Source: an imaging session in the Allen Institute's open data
# Seen but not answered: inhibitory neurons in the visual cortex of a mouse that kept running

This mouse could earn water by licking whenever a picture changed. It did so in time for 27 of 299 changes, and spent the hour running about 1.2 km. Most changes drew no lick at all. Yet on the changes it ignored, the inhibitory neurons of its primary visual cortex more than doubled their response within a fraction of a second, and then its legs often braked.

The session therefore separates registering an event from answering it. It also exposes two things that a busier performance might hide. Stopping for a single drop of water was followed by a lull of 15 to 20 seconds across the inhibitory population. And at sprinting speeds, a flat average concealed two opposing groups of cells.

## The circuit and the experiment

Cortical inhibitory neurons, or interneurons, come in several families. Parvalbumin cells restrain the cell bodies of excitatory neurons, and somatostatin cells restrain their dendrites. VIP cells and somatostatin cells inhibit each other (Millman et al., 2020), and further types crowd near the cortical surface. All three main families can become more active when a mouse runs while viewing a stimulus (Pakan et al., 2016). Local inhibition thus reflects both what the animal sees and what it is doing.

In this seven-month-old male, the calcium indicator jGCaMP8s was targeted to all inhibitory families without distinguishing them. The recording followed 728 cell bodies in a column 400 µm wide, at seven depths from 96 to 380 µm, roughly the bottom of layer 1 to layer 4. Each cell was sampled 9.5 times a second.

The mouse was head-fixed on a running disc, at a late stage of training. One of eight natural images flashed for 250 ms every 750 ms, repeating until another replaced it. The first five changes brought free water; after that, water required a lick within about 750 ms. Five minutes of grey screen came before and after the task, and the session ended with ten showings of a 30-second film.

Activity is given in standard deviations (SD) of each cell's own signal. Every cell body sits in a glowing mesh of inhibitory fibres, the neuropil, which leaks into its signal. Where that matters, a second, "strict" figure shows what remains when the surrounding glow is subtracted in full, which probably removes some real signal too. All numbers come from this one session.

## The legs reported changes that the tongue did not

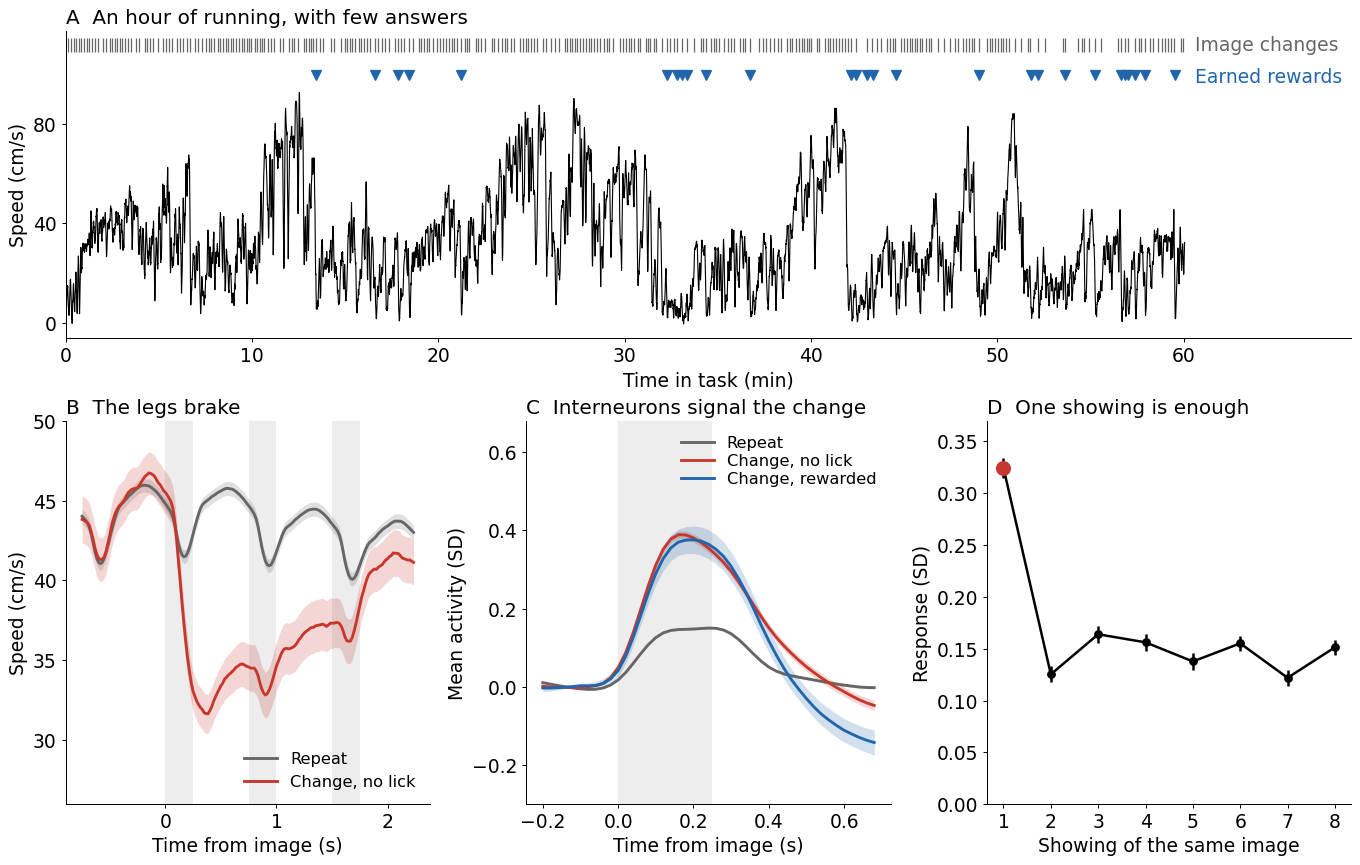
The mouse ran for 90% of the task, at a median of 31 cm/s (panel A). Its licking was sparse but not random: it licked promptly after 11% of changes and 2.5% of repeats. Another 42 changes drew a lick up to 1.5 seconds too late, where chance would give about 11. Fast running all but excluded a timely answer. The mouse earned water on 1 of 119 changes that it met at more than 40 cm/s, against 26 of 180 at lower speeds. It earned 16 of its 27 rewards in the last 20 minutes, when stray licks also more than tripled.

On 207 changes the mouse was running and made no lick within three seconds on either side. On these its speed fell from 46 to 33 cm/s (panel B). A repeated image caused only a brief stutter, leaving a loss of under 1 cm/s over the same interval. The mouse shed more than a quarter of its speed on 47% of ignored changes and 11% of repeats. Braking began about 120 ms after the new image appeared and was half complete at 200 ms. Rewarded licks came much later, at a median of 600 ms.

The mouse was not simply guessing when a change was due, since the last repeat before a change produced no lasting slowing. Braking was also undiminished when no water had come for more than five minutes.

Many misses were therefore not failures of the visual system. The braking could be the first step of a learned stop-and-lick sequence that was then abandoned. It could instead be a reflex: sudden light arrests running mice through a pathway from visual cortex to the superior colliculus (Liang et al., 2015). This session cannot choose between the two.

## Interneurons signalled the change whether or not the mouse licked

An ignored change raised the average interneuron by 0.32 SD, against 0.14 SD for a repeat of the same image, a factor of 2.4 (panel C; shading marks the image, and slow sampling smears the rise slightly). The excess was significant in 77% of cells (strict, 29%), and almost no cell preferred repeats. On any one flash, the population's pattern revealed 66% of ignored changes at a false-alarm rate of 5%, in stretches of the session not used to learn the pattern.

The cells also carried the identity of the picture. Their jump in activity at a single flash identified it, out of eight, on 75% of ignored changes and 53% of repeats. Their overall levels identified a repeated image 99% of the time, and almost as well in the grey gaps, probably because calcium lingers and builds over several flashes.

Rewarded changes evoked 0.32 ± 0.03 SD and ignored ones 0.32 ± 0.01 SD (mean ± standard error). With only 27 rewarded trials, a difference of up to about a fifth could be hidden. Even during sprints above 55 cm/s, when the mouse earned nothing, the response was 0.36 SD. Whatever blocked the lick did not noticeably weaken this signal.

The signal did bear some relation to the legs. It reached half its height about 70 ms after the change, some 130 ms before the braking did. Larger responses went with harder braking, with a correlation of 0.23 after allowing for image, prior speed and time in the session. That link is weak, and shrinks to 0.16 (p = 0.02) when the preceding image is also allowed for. Braking did not create the response: 51 changes with no appreciable slowing still evoked 0.29 SD, whereas repeats on which the mouse happened to brake evoked only 0.11 SD.

## One showing used up the excess

The average response did not adapt gradually. It fell from 0.32 SD on an image's first showing to 0.12 SD on the second, then stayed between 0.12 and 0.16 SD (panel D). A single quarter-second exposure left a trace that survived half a second of grey and had its full effect on the next flash.

Cells at 96 to 240 µm responded 2.6 times as strongly to a change as to a repeat, and cells at 301 to 380 µm 2.1 times (strict, 3.9 and 2.3). This need not mean that adaptation grows from layer to layer. The neuropil, with a ratio of 2.0 to 2.1 at every depth, makes up more of the signal of the deep cells. The mix of cells also changes with depth. Among the late-peaking cells described below, the upper and lower ratios were nearly equal, at 2.1 and 1.9.

The likely source of the excess is adaptation in the excitatory pathways that drive these cells. A repeated image arrives through synapses that have just been used, while a new image recruits rested ones. Models built on such synaptic depression reproduce both neural responses and mouse errors in this task (Hu et al., 2021). The timing here agrees: the excess lagged the ordinary visual response by about 15 ms, too little to resolve reliably, leaving scant time for a verdict to return from distant areas.

## A stop to drink was followed by a long lull

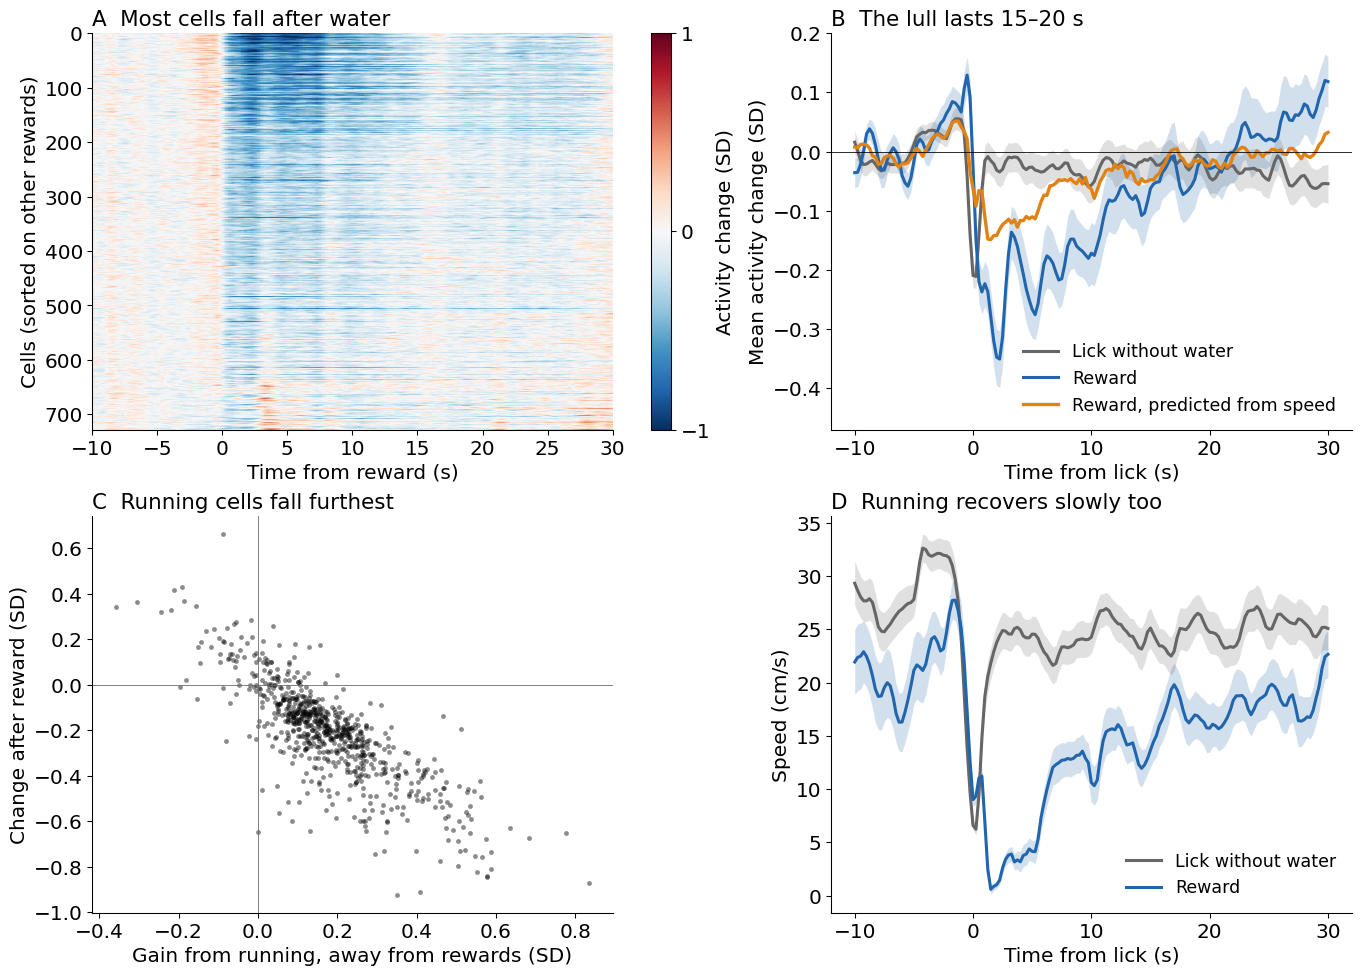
After an earned reward of 7 µl, most of the inhibitory population turned down (panel A). Between one and ten seconds later, 69% of cells were significantly less active than before (strict, 47%), and 2% were more active (strict, 5%). The average reached a low of 0.35 SD below baseline at about two seconds and took 15 to 20 seconds to recover (panel B). The fall followed 23 of the 27 rewards. Behaviour changed for just as long: the mouse stood almost still for five seconds, licked some 17 times, and only gradually regained its pace (panel D).

A brief stop to lick was not enough. On 68 occasions the mouse slowed and licked without getting water. Interneuron activity dipped then too, but recovered in about a second, as did running (panels B and D). The indicator can evidently follow a fast recovery, so its own slowness does not explain the lull.

The lull looks like the withdrawal of the drive that accompanies running. The cells that gained most from running at other times lost most after water, with a correlation of −0.81 (panel C). Whether water adds anything beyond a long stop is unsettled. The relation between speed and activity seen away from rewards predicted only 43% of the fall. But this mouse almost never stood still for long except to drink, and a description based on speed and licking over the whole task, rewards included, accounted for 90%. The safest reading is that drinking ushers in a different behavioural state, and inhibition follows it.

Vision continued through the lull. Repeated flashes evoked 0.12 SD, compared with 0.14 SD far from rewards, and activity levels still identified the image 97% of the time. The jump at each flash was less informative, at 36% correct against 52%, but slow movement far from rewards cost just as much.

Excitation by reward was scarce. During early learning of an auditory task, reward activates most VIP cells across the cortex, though more slowly in visual cortex (Szadai et al., 2022). Here only 8 of 728 cells (strict, 26) were significantly raised between half a second and two seconds after water. Between two and four seconds, 34 were (strict, 57; foot of panel A). Most of these tended to be quieter during running, so they may have been answering the stop. Perhaps a running mouse already holds its VIP cells near their ceiling, so that stopping to drink removes more excitation than the reward adds. A fall in acetylcholine would fit, but neither that nor pupil size was available.

## Sprinting pulled a fifth of the cells in opposite directions

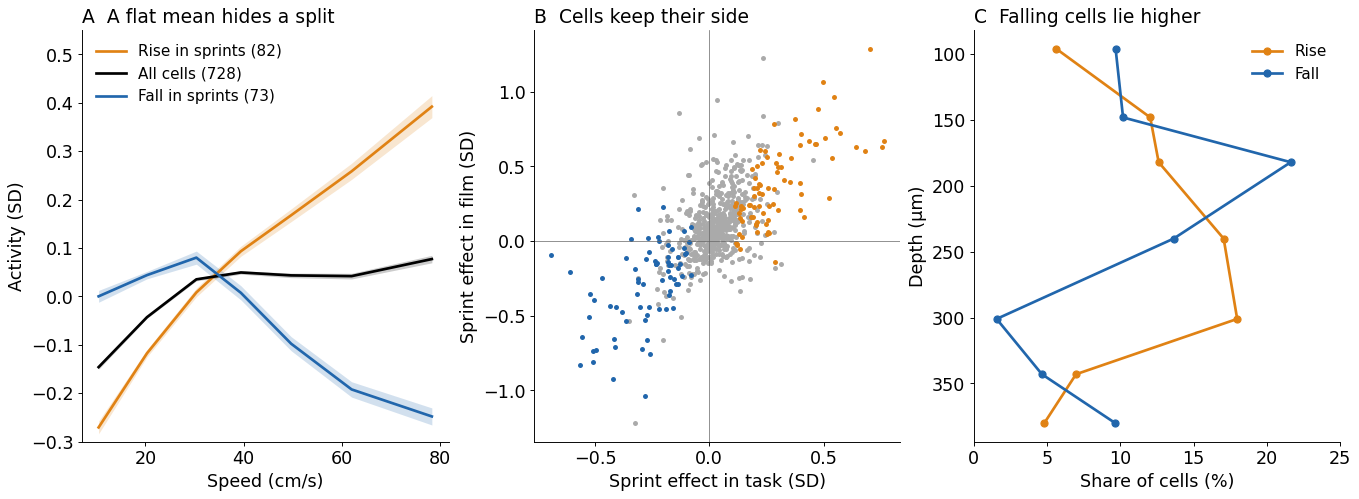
Going from slow movement (under 15 cm/s) to a moderate run (20 to 40 cm/s), away from drinking, raised activity in 66% of cells (strict, 39%) and lowered it in just four cells. This mouse also spent over nine minutes of the task sprinting above 55 cm/s, and over that range the average stopped climbing (panel A). The first step added 0.18 SD and the second only 0.03 SD.

Individual cells had not all saturated. In sprints 82 cells rose further and 73 fell, even by the strict measure, where chance would give about seven in total. The falling group was most active near 30 cm/s, and less active at full speed than when the mouse was barely moving. Its members made up 14% of cells down to 240 µm and 5% of those below, with a peak of 22% at 182 µm (panel C).

Cells largely kept their preferences. Sprint effects agreed between the early and late parts of the task (correlation 0.81). They carried over to the film (0.69; panel B) and the grey screen (0.68), so they needed neither the flashed images nor the task.

The two groups also kept different time. When the mouse slowed for a second or so in the middle of a fast stretch, the rising cells dropped with it, from 0.33 to 0.07 SD. The falling cells stayed low, at −0.14 SD, compared with +0.09 SD at the same speed during sustained moderate running. When a sprint ended altogether, they rebounded after two to three seconds. The rising cells thus follow the current pace, while the falling cells trail it.

Molecular subtypes of interneuron are known to differ, even in sign, in how they respond to brain state (Bugeon et al., 2022). The split could reflect such subtypes, or inhibition of one group by the other. Against a simple seesaw, the two groups rose and fell together during moderate running (correlation 0.6 between their averages, 0.10 between single cells). A duller rival also survives in part. Shaking at each stride cannot explain a fall that persists through slowdowns, but a sustained shift of focus with sprinting posture could. The falling cells' brightness and their fluctuations both shrank by 15%, as such a shift would predict. They are the least secure result here.

## Cells took turns within each flash

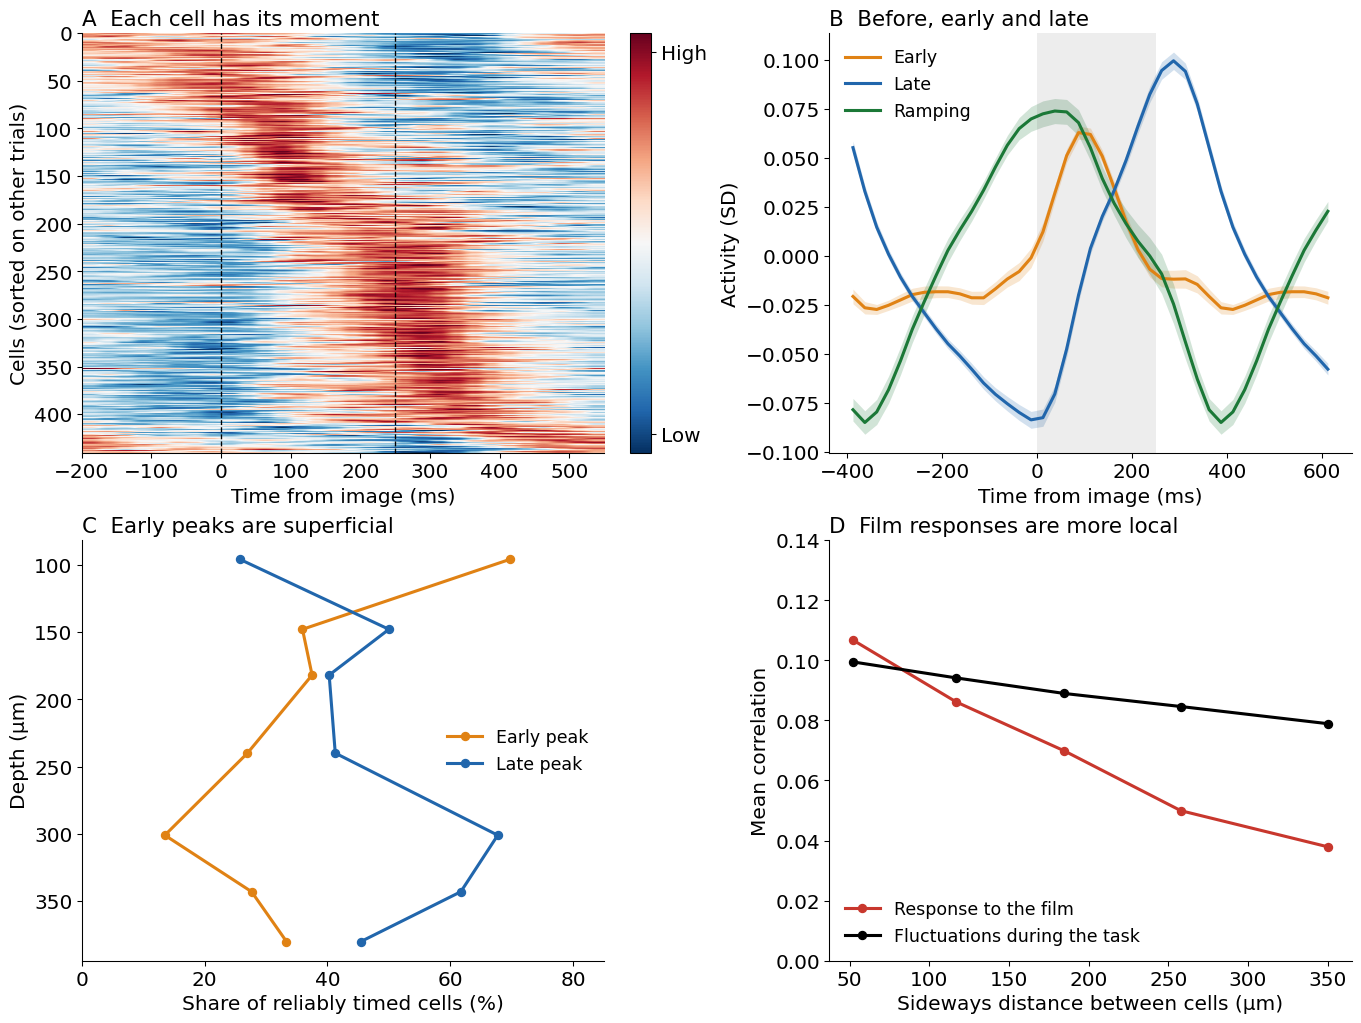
Averaged over some 3,000 repeats, 441 cells had a reproducible time course after the surrounding glow was fully removed (panel A). Their peaks gathered at two moments. One set of 150 cells peaked early, around 90 ms after the image appeared. Another 213 built up through the flash and peaked around 290 ms, just after it ended. Among cells peaking in this part of the cycle, 86% fell in the same class in separate halves of the trials.

Early peaks were commonest near the surface. At 96 µm, 70% of these cells peaked early. At 301 µm only 14% did, and 68% peaked late, although early cells became somewhat commoner again below that (panel C). Peak time is not arrival time, and a cell that fires steadily will accumulate calcium until the image ends. The pattern probably means that superficial cells are quickly cut off while deeper ones are driven throughout, though cell types also handle calcium differently. Early cells fell further after water than late ones (0.32 against 0.17 SD). Of the early cells, 60% were more active on the plain grey screen than during the image stream, compared with 34% of late cells.

A group of 62 cells, about half of them among the early peakers, began to climb during the grey gap before the next image and fell once it had appeared (panel B, where they are drawn separately). The mouse's pace also oscillated with the flashes, but 45 of these ramps survived allowing for speed. VIP cells are known to ramp in this way between familiar images (Garrett et al., 2020), which makes them the obvious candidates. Yet some 10 to 20, depending on how a ramp is defined, lay at 301 µm, so ramping was not confined to the superficial layers where VIP cells are commonest. The ramp could be anticipation or merely recovery from suppression by the previous image. No flashes were omitted in this session to test that.

If the ramping cells are VIP cells and the late ones include somatostatin cells, their mutual inhibition could produce this alternation. Those identities are guesses.

## Neighbouring cells were only slightly alike

The film drove a repeatable response in 98% of cells (strict, 89%), and allowing for running speed barely changed this. Among the 445 most reliable cells, pairs in different planes responded more alike when they lay above one another (panel D above). Their similarity fell from a correlation of 0.11 within 80 µm sideways to 0.04 beyond 300 µm (strict, 0.05 to 0.01), a larger fall than any shuffle of positions produced. Their moment-to-moment fluctuations during the task were shared more evenly, falling only from 0.10 to 0.08.

Behavioural preferences were intermingled. Across 1,072 pairs of neighbours less than 40 µm apart in the same plane, one cell's response to running, sprinting or reward said almost nothing about the other's (strict correlations between −0.03 and 0.05). Clustering as faint as the visual kind is not excluded, however. The gain from running did grow gently from one side of the column to the other, from 0.15 to 0.21 SD (strict, 0.12 to 0.15).

The visual gradient probably reflects the map of visual space, since nearby interneurons pool excitation from cells that view the same part of the screen. Signals about behavioural state appear to reach the whole column, with each cell's response set mainly by something other than its position, plausibly its type and receptors.

## What this session adds

Interneurons in this patch of cortex carried two kinds of message. A fast one marked a new image within a tenth of a second, and was as strong when the mouse ran on as when it collected its water. A slow one followed the animal through running, sprinting and drinking over seconds to minutes. The size of the fast message did not predict the lick, but the animal's pace did. The change evidently reached the cortex, and often the legs, yet the tongue usually answered late or not at all. Whether the mouse lacked thirst or a firm grasp of the rule, this recording cannot say.

